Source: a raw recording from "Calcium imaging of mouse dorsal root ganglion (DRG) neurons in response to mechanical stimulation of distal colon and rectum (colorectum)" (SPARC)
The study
The authors image calcium in mouse dorsal root ganglia (DRGs) still connected to the colorectum ex vivo, applying mechanical stimuli (distension, mucosal shear) and then chemicals, to characterize colorectal sensory neurons and map where they lie.

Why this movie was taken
It is one of many recordings across ganglia, mice and stimuli, not chosen for what it shows, and may be uneventful. It shows the L2 DRG of mouse 20200608 (female, 19.5 weeks, zymosan group; the record does not explain the group). The stimulus, read from the file name, is fluid flow along the colorectal lining (mucosal shear); onset times are not recorded. VGLUT2 sensory neurons express GCaMP6f (brighter when calcium rises); only a small share of a ganglion's neurons serve the colon. Top: widefield fluorescence, reduced in size. Bottom: same field, aligned, showing each spot's rise over baseline relative to its surroundings (black none, white 4%), lightly smoothed. It hides field-wide changes; focus shifts, movement or debris can light it up, and rings or crescents during shifts are probably dust. 175 frames, 0 to about 35 s (estimated); one frame in 12 was kept, so brief events can be missed. Scale unknown.

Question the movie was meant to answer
Do any neurons in this ganglion change calcium during mucosal shear, and if so, which and when?

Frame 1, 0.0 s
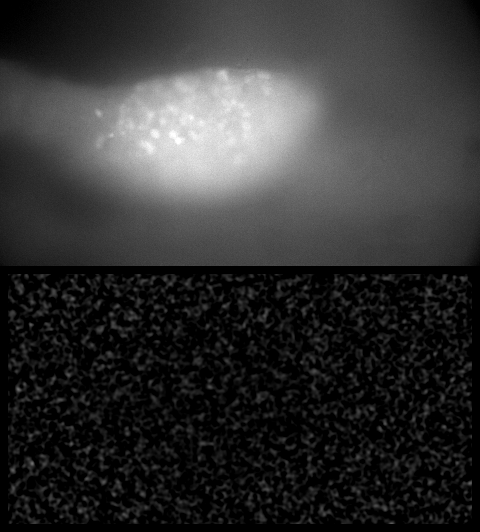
The L2 dorsal root ganglion holds the cell bodies of sensory neurons whose axons run out to peripheral tissue and, by a central branch, toward the spinal cord. In this preparation a few of them should still be connected to the colorectum. When flow shears the lining, mechanically gated channels in a sensitive ending would depolarize it, and spikes would travel up the axon and invade the soma. There voltage-gated calcium channels open, and GCaMP6f reports the calcium entry with a fast rise; in a similar preparation it returned to baseline within 1 to 2 s in DRG somata (PMC6513768). The soma is thus a remote readout of events in the gut wall, and most neurons here, serving skin, muscle or other organs, should stay silent.

At the start the ganglion looks quiet. Dozens of round somata are resolved across one side of the oval ganglion, with a few scattered where it tapers into the attached nerve or root; the rest is diffuse glow, probably from neurons out of focus. The brightest somata need not be active, since resting brightness also reflects sensor expression, resting calcium and depth. The rise map shows only fine noise, a little weaker over the bright ganglion than in the bath, so no neuron stands above its baseline yet.

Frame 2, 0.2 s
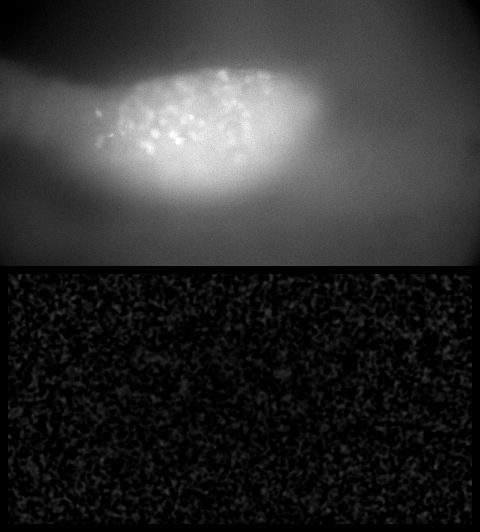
The ganglion's neurons stay at rest over this fifth of a second: no soma rises above its own baseline, and the same somata hold the same relative brightness as before. The rise map carries only fine grain, weaker by about a third than at the start over ganglion and bath alike, so its fading is a drop in noise rather than calcium leaving cells.

The interval is short but still informative. In other neurons GCaMP6f climbs within tens to about a hundred milliseconds of a spike burst, so a strongly firing, in-focus cell could already have begun to show. Even single spikes usually raised GCaMP6f by more than 3% in DRG somata recorded in a similar preparation (PMC6513768), but here glow from out-of-focus cells would dilute the rise of a dim or deep soma. The silence therefore fits either flow that has not yet reached the lining or a ganglion with few shear-sensitive colorectal neurons in focus; the frames cannot yet separate these.

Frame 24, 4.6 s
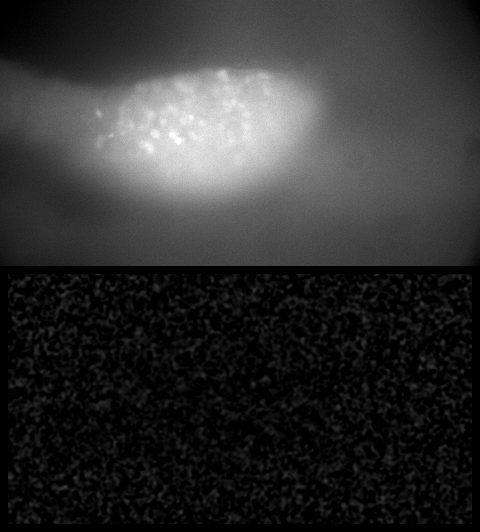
The ganglion's neurons remain at rest through these 4.4 seconds. No soma rises and holds above its baseline, and the in-focus cells, including the scattered ones toward the attached nerve or root, keep the same relative brightness. The grain in the rise map is still somewhat fainter over the ganglion, as expected where more light makes fractional noise smaller, so a responding soma should stand out better there than in the bath.

The longer silence says more than the earlier one. A slowly adapting afferent firing throughout flow would keep calcium channels opening and GCaMP6f raised for seconds, so sustained strong firing in these cells is unlikely so far. Ongoing spontaneous discharge is harder to exclude, because steady calcium would be absorbed into the baseline. Flow may not have begun, or the visible cells may mostly serve other tissues.

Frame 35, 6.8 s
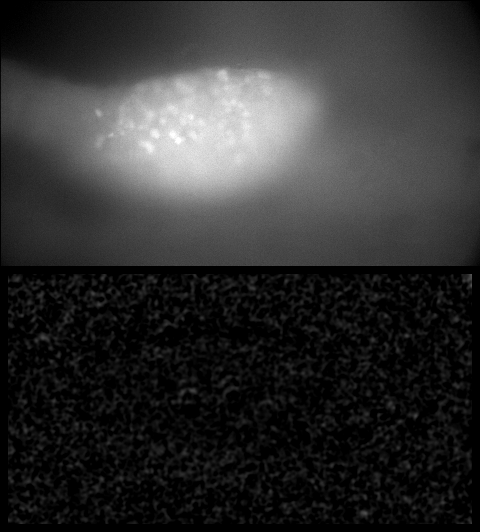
The ganglion's neurons still show no convincing calcium response, but by 6.8 s the tissue has probably begun to move slightly. The somata keep their relative brightness and arrangement, and the only new features in the rise map are faint, thin arcs over the middle of the neuron field, with dark gaps beside them. Calcium entering a soma should fill a compact, cell-sized disc, because GCaMP6f is spread through the cytoplasm. Arcs like these fit dust or edges displaced against the aligned tissue better, and a narrow blank margin at the frame edge suggests that this frame was shifted to realign it.

The movement could be a pull carried along the attached nerve as flow starts to disturb the colorectum, but that is a guess: bath flow or stage drift would do the same. If it does mark flow onset, any shear-sensitive neurons in focus have not yet fired enough to show.

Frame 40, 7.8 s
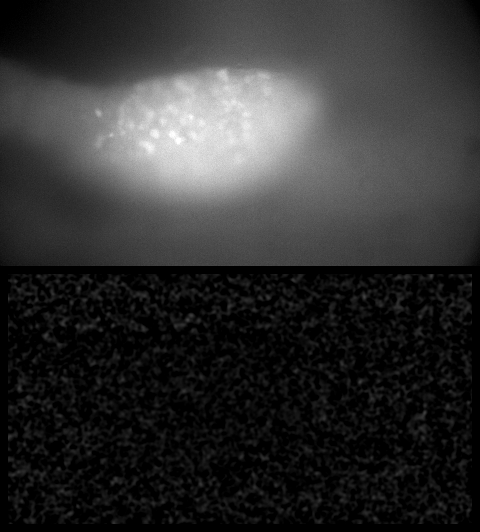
The ganglion's neurons are still at rest, and the small displacement suspected at 6.8 s has almost reversed. The faint arcs over the neuron field persist at 7.0 s and have faded into the grain by about 7.4 s, when the blank realignment margin also disappears; the somata are then still more than halfway displaced and reach nearly their original place by 7.8 s. The whole excursion is only a fraction of a soma's width. Arcs that appear and fade with the displacement, without ever filling into a soma-sized disc, support movement rather than calcium being cleared from a cell.

A return within about a second looks like soft tissue recoiling from a brief nudge, or a small stage or bath disturbance. A steady pull from continuous flow would more likely have held the ganglion displaced, so this weakens, without excluding, the guess that it marked flow onset.

No soma rises during the excursion or the return. A GCaMP6f transient from a strong burst should span several of these samples, so the neurons in focus probably did not fire strongly with the disturbance.

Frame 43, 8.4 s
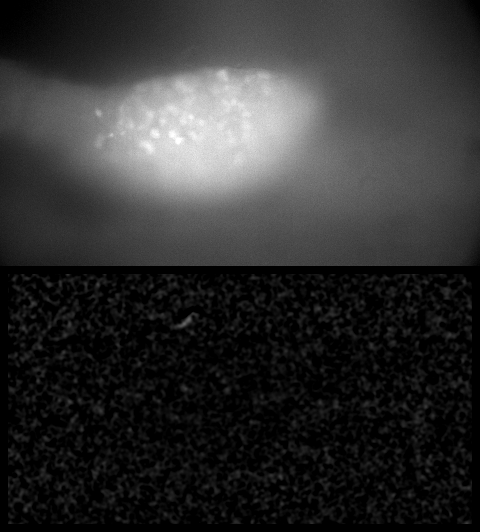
The ganglion's neurons stay silent, and the one new signal of this interval comes from a strand of tissue swinging beside them. A short fluorescent strand lies just beyond the ganglion's margin, where no somata are resolved, and it has been faintly visible there from the start. At about 7.8 s it begins to move toward the ganglion, and by 8.4 s it has shifted by roughly a third of a soma's width. The streak in the rise map is the side it moves onto; the side it leaves darkens in step. Calcium entering an axon should instead brighten the strand along its own course without a matching loss.

The ganglion itself lay almost back in place as this began, so the strand moves on its own, as a loosely attached fibre or shred of capsule would in moving fluid. Its identity is not resolved.

If bath movement is shifting the strand, it still says nothing certain about flow in the colorectum. Within the ganglion, the in-focus somata hold their relative brightness, with no sign of a shear response.

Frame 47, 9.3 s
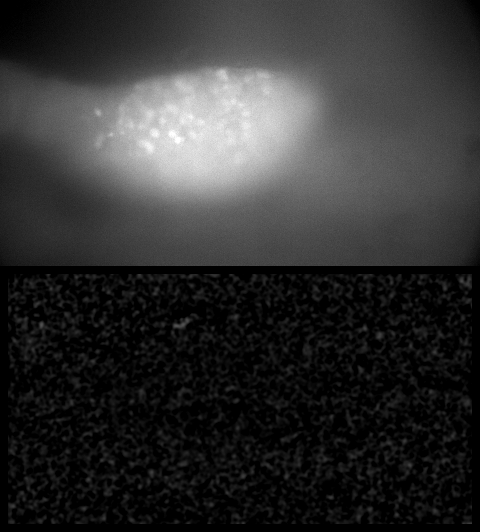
The ganglion's neurons give no clear response while the strand beyond their margin swings back. The strand lies farthest toward the ganglion, by nearly half a soma's width, from about 8.6 to 8.9 s and has recovered part of the way by 9.3 s, which is why the streak is steady and then weakens and breaks up. A fade over several tenths of a second could resemble calcium being pumped out of a fine axon, but the darkening on the side the strand left fades along with it, so displacement explains both.

Within the ganglion, the somata shift together by a very small amount and keep their relative brightness, so the tissue has probably begun to drift again. One dim soma in the part of the neuron field nearest the strand brightens by roughly half a percent from about 8.9 s, barely above the grain. Weak calcium entry or the drift could do this, so it only deserves watching.

Over nine seconds, the cells in focus have given no strong response, although flow may not have started.

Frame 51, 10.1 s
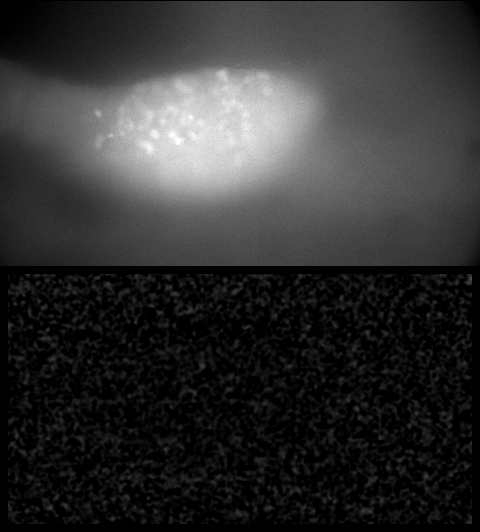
The ganglion moves again, and most of its neurons show no calcium response. A faint crescent appears among the somata at about 9.5 s, is clearest at 9.7 to 9.9 s and is nearly lost in the grain by 10.1 s. This time course would suit a brief GCaMP6f transient, but calcium spreading through a soma should fill its disc, and this signal stays a thin arc beside a dark gap. The somata meanwhile shift together by about as much as at 6.8 s, and blank realignment margins return, so dust standing still while the tissue is realigned is the likelier source.

The strand outside the ganglion is back near its resting place by 10.1 s, and its streak has gone. The dim soma that brightened slightly by 8.9 s is still raised by about half a percent. It did not brighten during the equally large displacement around 7 s, so movement alone does not account for it well, but the shape is ragged and the rise is close to the noise.

Repeated small displacements could come from gut movement or flow pulling on the nerve, but bath or stage motion would do the same, so shear onset remains unknown.

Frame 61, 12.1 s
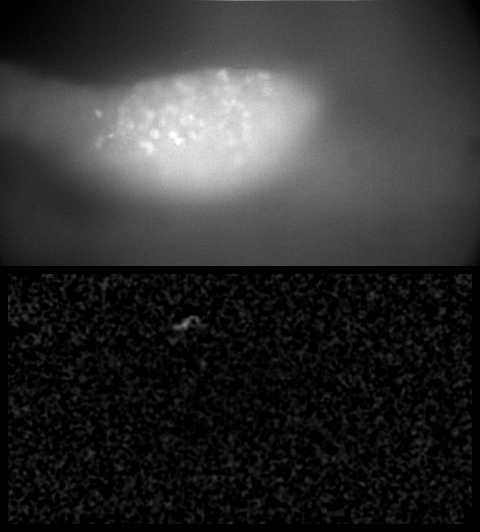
One neuron now shows the best candidate calcium rise so far. The dim soma that had been slightly raised brightens as a compact, soma-sized disc from 11.3 s, reaches about 1% over its surroundings at 11.7 to 11.9 s and is still bright at 12.1 s. It fills in rather than forming an arc, it coincides with a resolved cell body, and it stays bright although the tissue, displaced again until 11.7 s, is back in place by 12.1 s. A short burst of spikes, with calcium entering the soma and GCaMP6f brightening, fits this better than displacement does. The same soma brightens as a similar disc in a separate distension recording of this ganglion, as a colorectal mechanosensory neuron might, although the tissue was moving there too.

Outside the ganglion, the strand swings toward it weakly around 11 s and strongly by 11.9 to 12.1 s, so the bent line returning there is movement again.

The rise falls within a spell of tissue movement. Flow starting in the colorectum could cause both, but onset is not recorded, so the link to shear is a guess.

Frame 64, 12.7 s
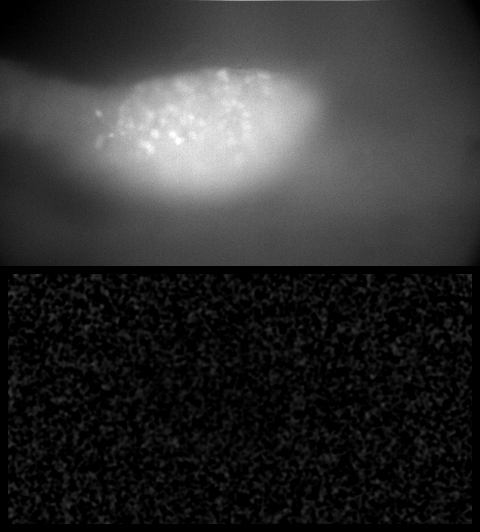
The candidate soma returns to rest. Its GCaMP6f signal falls from about 1% at 12.1 s to 0.6% at 12.3 s and 0.3% at 12.7 s, while the ganglion itself hardly moves. A decay over roughly a second is what pumps and exchangers clearing calcium after a brief burst should give; in a similar preparation, GCaMP6f in DRG somata recovered within 1 to 2 s (PMC6513768). The disc loses its shape as it dims, and so small a signal still leaves some doubt. No other soma rises with it, so if this neuron fired, it fired alone among the cells in focus.

The strand beyond the margin is at its farthest toward the ganglion at 12.3 s and has moved most of the way back by 12.7 s. The streak dims along with the dark band beside it, which confirms a displaced fibre rather than a firing axon.

Mucosal afferents in the mouse colon are described as silent at rest and as giving a brief burst to light stroking (PMC6288476), so a single short rise would suit such a cell. Flow onset remains unknown, so the match is only suggestive.

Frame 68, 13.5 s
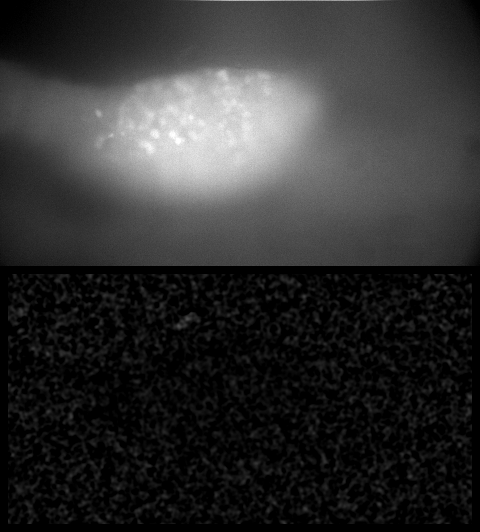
The ganglion's neurons stay silent, and the only signal that returns is again the strand outside them. The candidate soma is back at its baseline by about 13 s. A faint, elongated patch appears by 13.3 s and is slightly longer and stronger at 13.5 s, over the strand just beyond the margin. Nothing stood clearly above the grain there from 12.7 to 13.1 s.

The strand shifts toward the ganglion once more, but less than half as far as at its earlier peaks. The somata show no shift this time, so the strand is moving on its own, probably carried by fluid or by tissue it is attached to. The rise is fast enough for GCaMP6f, but a loss on the strand's far side accompanies it, which a bursting axon would not produce.

In-focus somata, including those toward the attached nerve or root, keep their relative brightness. No further response follows the brief rise near 12 s, and flow onset remains unknown.

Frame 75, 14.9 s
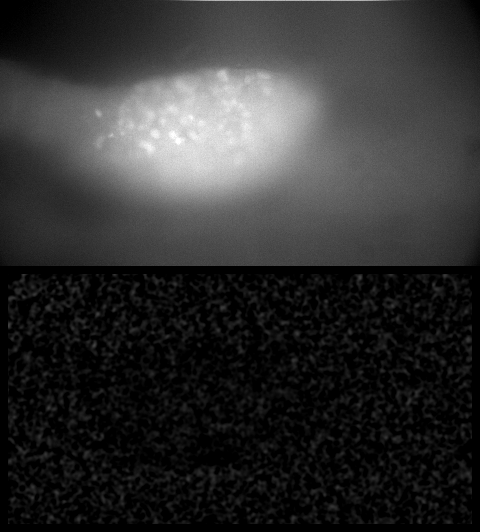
The ganglion's neurons stay at rest, and the strand beyond their margin has come to a stop. Its patch is weaker and shorter at 13.7 s and lost in the grain by 13.9 s as the strand settles into its resting place. No soma brightened with it or after it. The ganglion has also stopped making the small excursions of the last several seconds, so whatever disturbed the tissue and the strand has probably ended or become steady.

By 14.5 s a dim zone lies along the ganglion's blurred edge opposite the resolved somata, and it persists to 14.9 s. The somata are no crisper than before, so a clear change of focus is not supported. A fall in GCaMP6f in resting neurons is also unlikely, since the zone is broad, contains no resolved cells and amounts to a few tenths of a percent; something drifting across the light path or a slight tilt of the tissue could do it.

No soma responds in this interval, and flow onset remains unknown.

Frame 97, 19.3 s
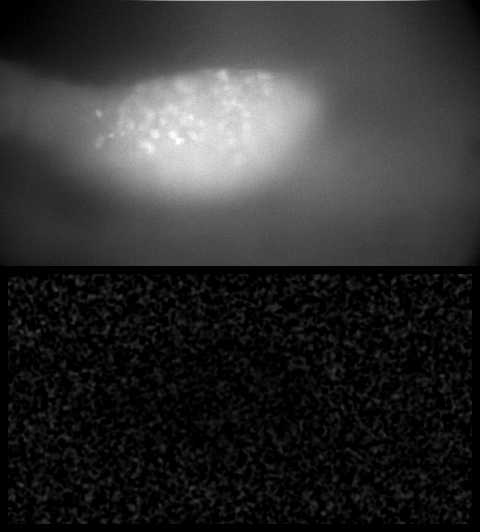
The ganglion's neurons stay at rest for these 4.4 seconds. No soma rises above the grain, and the brightest cells and those scattered toward the attached nerve or root keep their relative brightness. The strand beyond the margin is still as well.

The whole ganglion dims by about 0.6% between 14.9 and 19.3 s, most of it within the first second. The bath dims too, by somewhat less, so changing illumination or stray light probably accounts for much of this, rather than calcium falling in many neurons together; the rise map, which compares each spot with its surroundings, hides it. The dim zone along the blurred edge varies in strength, is still present at 18.5 s and is lost by 19.3 s.

Because this stretch is calmer, the silence is more informative. Sustained firing that began here should have held GCaMP6f up across many samples, and even a short burst should have lasted several, given recovery over a second or two in DRG somata. So no strong shear response, brief or sustained, is visible in the in-focus cells. Flow onset remains unknown.

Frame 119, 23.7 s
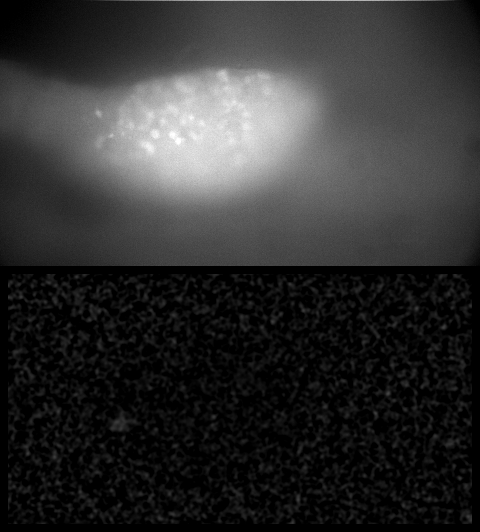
One neuron, or a small group, at the end of the ganglion nearest the attached nerve or root may now be raising its calcium. A compact, faint patch first stands above the grain at about 21.7 s, climbs over the next two seconds and is at its strongest at 23.1 to 23.7 s, holding its place. It lies inside the ganglion, at the edge of the resolved somata, unlike the swinging strand beyond the margin.

The patch fills in rather than forming an arc, but it is about twice as wide as a resolved soma and rises only 0.6 to 0.8% on average, about 1% at its brightest. An out-of-focus neuron, its light blurred and diluted by the surrounding glow, could produce this. The slow climb is not that of a single spike; it would suit continued firing, with transients summing as calcium enters faster than it is cleared.

The ganglion is not being displaced at this time, and the somata are no crisper when the patch appears than at 19.3 s, so a focus shift does not explain its onset. Other somata show no convincing rise, and with flow onset unknown the signal cannot yet be tied to shear.

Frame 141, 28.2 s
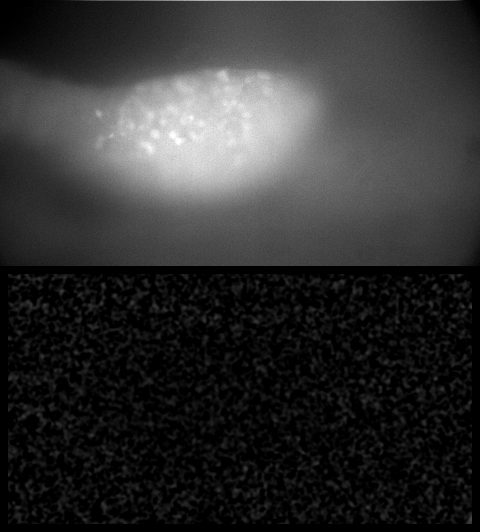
The candidate neuron or small group near the attached nerve or root returns slowly toward baseline. Its patch stays strong until 24.1 s, falls to about half to two-thirds of its peak from 24.5 to 25.3 s, is down to about half at 25.9 s and reaches the noise by about 27.5 s. Counting from 21.7 s, the signal lasted nearly 6 s and faded without drifting far or breaking into arcs.

This is much longer than the recovery of GCaMP6f from one spike in DRG somata, 1 to 2 s in a similar preparation (PMC6513768). A spell of repeated firing that slows before it stops would keep calcium entering while pumps and exchangers clear it. The in-focus somata are as crisp during the fade as at the peak, which weakens the focus explanation, although a local shift in depth remains possible for so faint and blurred a signal.

No other soma rises. If this was a shear response, it was a slow, weak one, but without a known flow onset it could equally be spontaneous firing.

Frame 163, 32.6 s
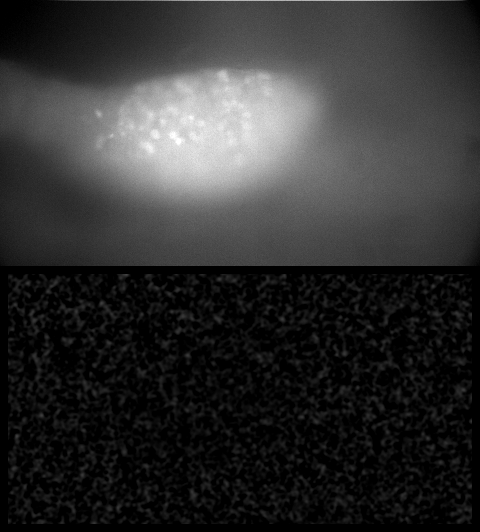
The ganglion's neurons stay at rest through these 4.4 seconds. No soma rises convincingly above the grain, the cells in focus keep their relative brightness, and the strand beyond the margin is still. The neuron that brightened near 12 s is quiet as well.

The candidate neuron or small group near the attached nerve or root does not fire detectably again. The somata are no crisper at 32.6 s than at 28.2 s, so this stretch does not test whether a focus shift could recreate the patch. The ganglion continues a very slow, smooth drift of well under a tenth of a soma's width, too small to disturb the reading.

A slowly adapting afferent driven by continuing flow should have kept its GCaMP6f raised across many samples, and even a short burst in an in-focus cell should have lasted several of them. None does either, so no strong response is under way. With the recording nearly over, any shear response here was at most weak and limited to one or two cells, and flow onset remains unknown.

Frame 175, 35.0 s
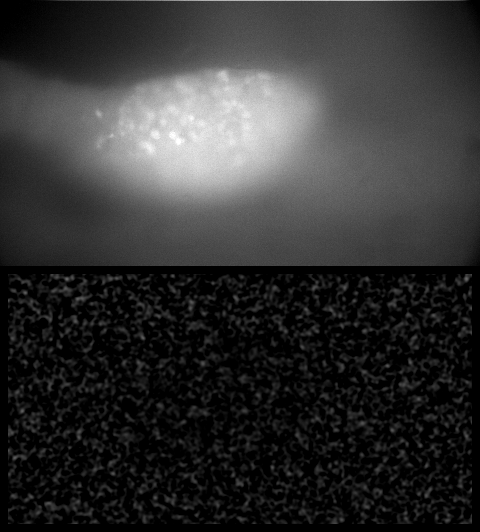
The ganglion's neurons end the recording at rest: no soma rises convincingly above the grain between 32.6 and 35.0 s, and neither candidate nor the strand beyond the margin becomes active again. The grain strengthens at 35.0 s over ganglion and bath alike, as it did at the very start, so it probably reflects less smoothing at the ends of the recording rather than calcium entry.

Over the whole movie, two neural events are plausible: one dim soma that rose by about 1% near 12 s, and the blurred patch from about 21.7 to 27.5 s that could be an out-of-focus neuron. No in-focus neuron shows a strong, sustained response. In another shear recording of this ganglion, one soma rose nearly 3% and stayed high for about 12 s; at that cell's position here nothing comparable happens, so such a response would have been seen. Silence would be expected if few cells here serve the colorectum, if their endings are insensitive to this flow, or if flow was weak or absent during these 35 s. Without an onset time, the movie cannot choose among these, and silent neurons cannot be called shear-insensitive.

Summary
The L2 ganglion houses sensory somata, a few of which probably serve the colorectum. Shear that excites an ending should send spikes to its soma, where calcium entry brightens GCaMP6f; pumps and exchangers then clear the calcium.

For most of the 35 s the resolved neurons stayed at rest. The ganglion made small excursions between about 6.2 and 12 s, which probably caused the faint arcs among the somata at 6.8 to 7.0 s and 9.5 to 9.9 s. Between about 7.8 and 13.7 s a fluorescent strand just beyond the margin swung toward the ganglion four times; its streaks gained light on one side and lost it on the other, so they were displacement, not a firing axon.

Two neural events are plausible. One dim, resolved soma was slightly raised from about 8.9 s, rose by about 1% at 11.7 to 12.1 s and was back at rest by 13 s. A blurred patch near the attached nerve or root appeared at 21.7 s, was strongest near 23 to 24 s and faded by about 27.5 s.

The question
The movie answers partly. No in-focus neuron showed a strong, sustained calcium rise. In another shear recording of this ganglion one soma rose nearly 3% and stayed high for about 12 s, and at its position here nothing comparable occurred. Two candidates changed weakly: the soma near 12 s, which probably gave a short burst, and the patch from 21.7 to 27.5 s, which could be an out-of-focus neuron firing for several seconds.

Without a flow onset, neither can be tied to shear. Out-of-focus cells, weak spiking in dim cells and steady firing absorbed into the baseline could be missed, so silence does not prove insensitivity. Few responders would be unsurprising: mucosal afferents are only about 4% of mechanosensitive mouse splanchnic colonic afferents, against 25% in the pelvic nerve (PMC6288476), if L2's colorectal axons run in the splanchnic nerves.

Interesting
1. The soma that rose near 12 s also brightened as a similar disc in a distension recording of this ganglion. It could be a colorectal afferent driven by both stimuli. Such muscular-mucosal cells are described only in the pelvic pathway of mice (PMC6288476), so this would be unexpected at L2. The tissue was moving in both recordings, although displacement predicts the signal poorly. Confidence is low to moderate. Repeated, timed flow and distension with a calcium-insensitive channel would test it; retrograde tracing from the colorectum would test its target.

2. The patch near the nerve or root took about two seconds to climb, lasted nearly 6 s and stayed in place, with no matching gain in sharpness. Summed firing in a deep neuron would explain it; a local change in depth could too (low to moderate confidence). Refocusing on that spot during repeated flow with no-flow controls would decide.

3. The ganglion's excursions and the strand's swings clustered between 6.2 and 13.7 s, followed by calm, and the first soma rose within that spell. Flow starting, or the colorectum contracting, might tug the tissue and excite an ending together; bath or stage motion is equally possible (low confidence). Filming the gut alongside logged flow, then cutting the nerve, would separate these.

